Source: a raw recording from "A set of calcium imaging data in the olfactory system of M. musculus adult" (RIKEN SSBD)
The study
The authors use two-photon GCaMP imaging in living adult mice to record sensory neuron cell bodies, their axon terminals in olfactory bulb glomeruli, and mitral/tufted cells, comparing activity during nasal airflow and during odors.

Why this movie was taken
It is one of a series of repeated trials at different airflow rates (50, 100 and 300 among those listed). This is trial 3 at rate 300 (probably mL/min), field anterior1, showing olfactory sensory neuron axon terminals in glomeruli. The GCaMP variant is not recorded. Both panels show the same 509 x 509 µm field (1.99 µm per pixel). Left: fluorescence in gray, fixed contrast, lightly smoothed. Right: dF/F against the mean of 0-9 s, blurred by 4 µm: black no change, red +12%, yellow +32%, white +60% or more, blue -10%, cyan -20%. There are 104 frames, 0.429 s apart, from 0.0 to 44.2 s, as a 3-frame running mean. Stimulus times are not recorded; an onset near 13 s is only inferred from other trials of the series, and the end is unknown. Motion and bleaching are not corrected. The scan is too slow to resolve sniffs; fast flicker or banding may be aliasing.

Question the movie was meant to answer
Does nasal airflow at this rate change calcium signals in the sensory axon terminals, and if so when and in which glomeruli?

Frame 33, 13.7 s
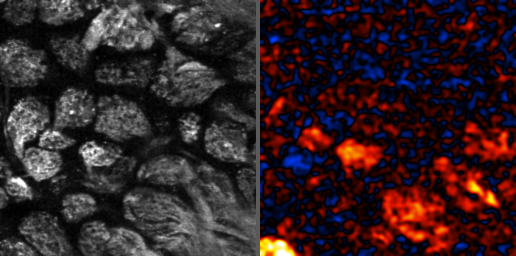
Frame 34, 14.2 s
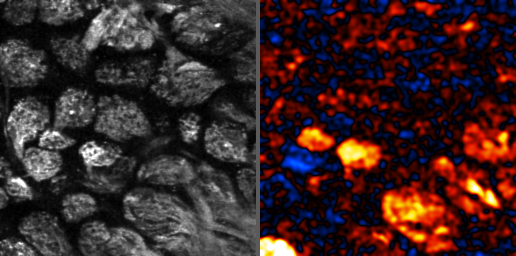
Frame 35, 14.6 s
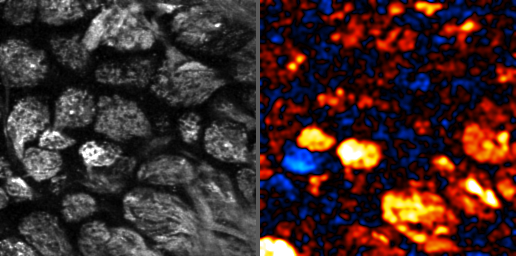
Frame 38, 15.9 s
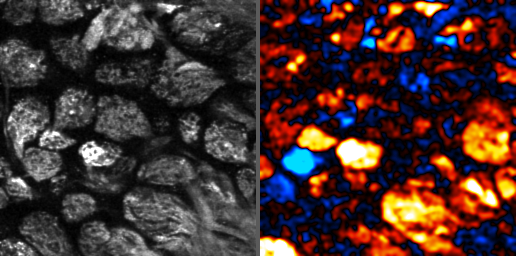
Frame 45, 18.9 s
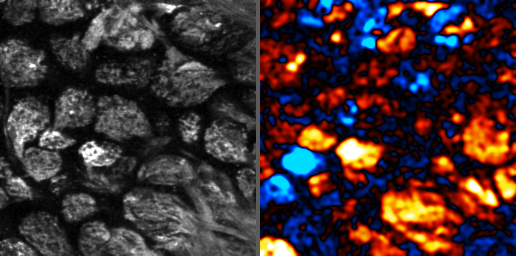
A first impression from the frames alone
One receptor population loses a large share of its terminal calcium signal and takes far longer to recover than the driven axons. Seen: during inferred airflow this glomerulus dims evenly up to its border, passing the 20% display limit by about 15.4-15.9 s and reaching about 40% below baseline in raw fluorescence per the notes. It is still deep when the driven glomeruli have emptied at 26.2 s, and a patch near 10% remains at 44.2 s. Follows from GCaMP physiology: if the fall is calcium, at least that share of resting fluorescence was calcium-dependent, so these axons probably had strong tonic activity. Inference: airflow may silence a tonically active receptor population through less firing in the nose or a slow change in its transduction cascade. Lasting presynaptic GABA-B/D2 inhibition is an alternative. Clearance and GCaMP decay alone do not explain more than 10 s of lag, since driven terminals empty in about 3 s. A 4% dip before onset and about 0.4 µm of late drift limit the reading of the final residue.

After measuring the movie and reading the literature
Airflow dims one glomerulus, which recovers slowly
In one field of one mouse's olfactory bulb, a cluster of smell-nerve endings lost fluorescence during inferred nasal airflow in all six trials opened, clearly in the three at the highest flow, where it also recovered several seconds later than brightened clusters switched off; why it dims is untested.

What could not be tested comes first: cause. There is no recording of the matching cell bodies, no blocker, no calcium-insensitive marker, no stimulus trace and no zero-flow trial. Everything comes from one field, and airflow timing is inferred.

What is seen: one glomerulus, about 58 µm across, dims while its small neighbour brightens. In the main trial it loses 42% on average over 18-23 s, evenly to its border, with its fine texture kept and a local shift of at most 0.08 pixel. A fixed disc placed without regard to the response, compared with nine neutral glomeruli, gives 44%, 41% and 42% in the three rate-300 trials, and no disc elsewhere was as low. At rate 100 the loss is 22% and borderline; at rate 50 it is 12% in both trials and not separable from noise. Dimming is therefore clear in 3 of 6 trials and in the same direction in 6 of 6; a flow dependence is suggested, not established. A second glomerulus at the left edge dims by about 24-26% in the rate-300 trials.

Recovery is slow in 3 of 3 rate-300 trials: half recovery at 27.5-30.0 s, against 24.0-24.5 s for driven glomeruli. That is a lag of 3-6 s, not more than 10 s. At rate 50 slow recovery is not shown: uncorrected half recovery is near 25-26 s. The last 10% in this trial is weak evidence, because trial 3 was falling before onset and the residue in other trials depends on the correction.

Dimming also develops slowly, with a time constant of 2.8-3.9 s at rate 300. A simulated abrupt calcium fall through a saturating indicator and the running mean gave at most 1.0 s. At rate 100 the central driven glomerulus has nearly finished by 17-19 s while this one remains dim. Both point away from sudden silencing and from ongoing inhibition by these neighbours, but unseen glomeruli or long-lasting GABA-B/D2 action remain possible.

The best explanation is a gradual loss of tonic drive in the nose, about 55%, either direct or because air washes out a ligand. Presynaptic inhibition is about 28%.

The nearest paper I opened, PMC13116878, reports tonic glomerular activity dependent on sensory spiking and airflow, but the passages read show no airflow pulse lowering a glomerulus. Inhibitory sensory-axon responses to odours are known (PMC7335155). Iwata 2017, the likely source, could not be read and may already plot this trace. What may be new is the slow loss in a sensory glomerulus under airflow.

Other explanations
1. Presynaptic GABA-B/D2 inhibition (about 28%). For: delayed, slow, neighbours driven. Against: outlasts imaged neighbours' response at rate 100, and McGann 2005, as cited in PMC7335155, found it largely intraglomerular. Unseen glomeruli and long-lasting inhibition are not excluded. Needed test: blockers; cannot be run.
2. Contaminant in the air acting as inverse agonist (about 8%). Fits graded, slow dimming. Needed test: purified air; cannot be run.
3. Focus or tissue shift (about 4%). Against: shift at most 0.08 px, sharp border, unchanged control; nine neutral glomeruli stay at -0.03 to +0.21 over the plateau in the three rate-300 trials. Likely for the red/blue pairs at the top edge; may feed the end residue. No axial stack.
4. Vessel absorption (about 2%). Against: step-like border beside a rising neighbour.
5. Cell pH change on GCaMP (about 2%). Not testable.
6. Bleaching (under 1%). It recovers and is local.

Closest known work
Nearest opened: PMC13116878 (passages read). Same: glomeruli have tonic basal calcium that depends on receptor-cell spiking and airflow and can be lowered. Differs: sensor not confined to sensory axons; nostril plugging lowers activity; no glomerulus lowered by an airflow pulse in the passages read. PMC7335155 (passages read): sensory-axon imaging; inhibitory responses under odours mentioned, no airflow-driven decrease in the passages read. PMC3578271 (passages read): odour inhibits tonically active juxtaglomerular cells, which resume rapidly. PMC6597857 (passages read): clean-air inhalation can suppress mitral/tufted cells, not sensory axons. PMC12506969 (passages read): mice discriminate airflow. PMC5676773 (abstract only): odours inhibit tonically active fly sensory neurons. Not opened: Iwata 2017 and Inagaki 2020; unavailable: PMC4299258, PMC6596515. Left as possibly new: airflow-driven loss of signal in one sensory glomerulus with recovery several seconds slower than driven ones turn off, 3 of 3 trials at rate 300.

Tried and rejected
Drift or focus as main cause. Noise: rejected in 3 of 3 rate-300 trials, borderline at rate 100, not rejected at rate 50. Circular ROI choice: a fixed disc gives the same size. Copied trials: residuals uncorrelated. Saturation; display scaling. Simple indicator saturation as the cause of the slow fall. Not accepted: lasting end residue; 'about ten times slower' as a general ratio (it is roughly 6-14 fold by fitted tau in three trials, and those fits have a free offset); slow recovery at rate 50. Not used: fits that reached their bounds.
Processing: the 3-frame running mean blurs timing by about 0.4 s and cannot create a 3-6 s lag. A single optical plane cannot exclude a slow axial shift. The unknown detector offset and 8-bit display make the absolute fraction uncertain, not the sign. Frames were complete (104 of 104), so excerpting is not a cause.

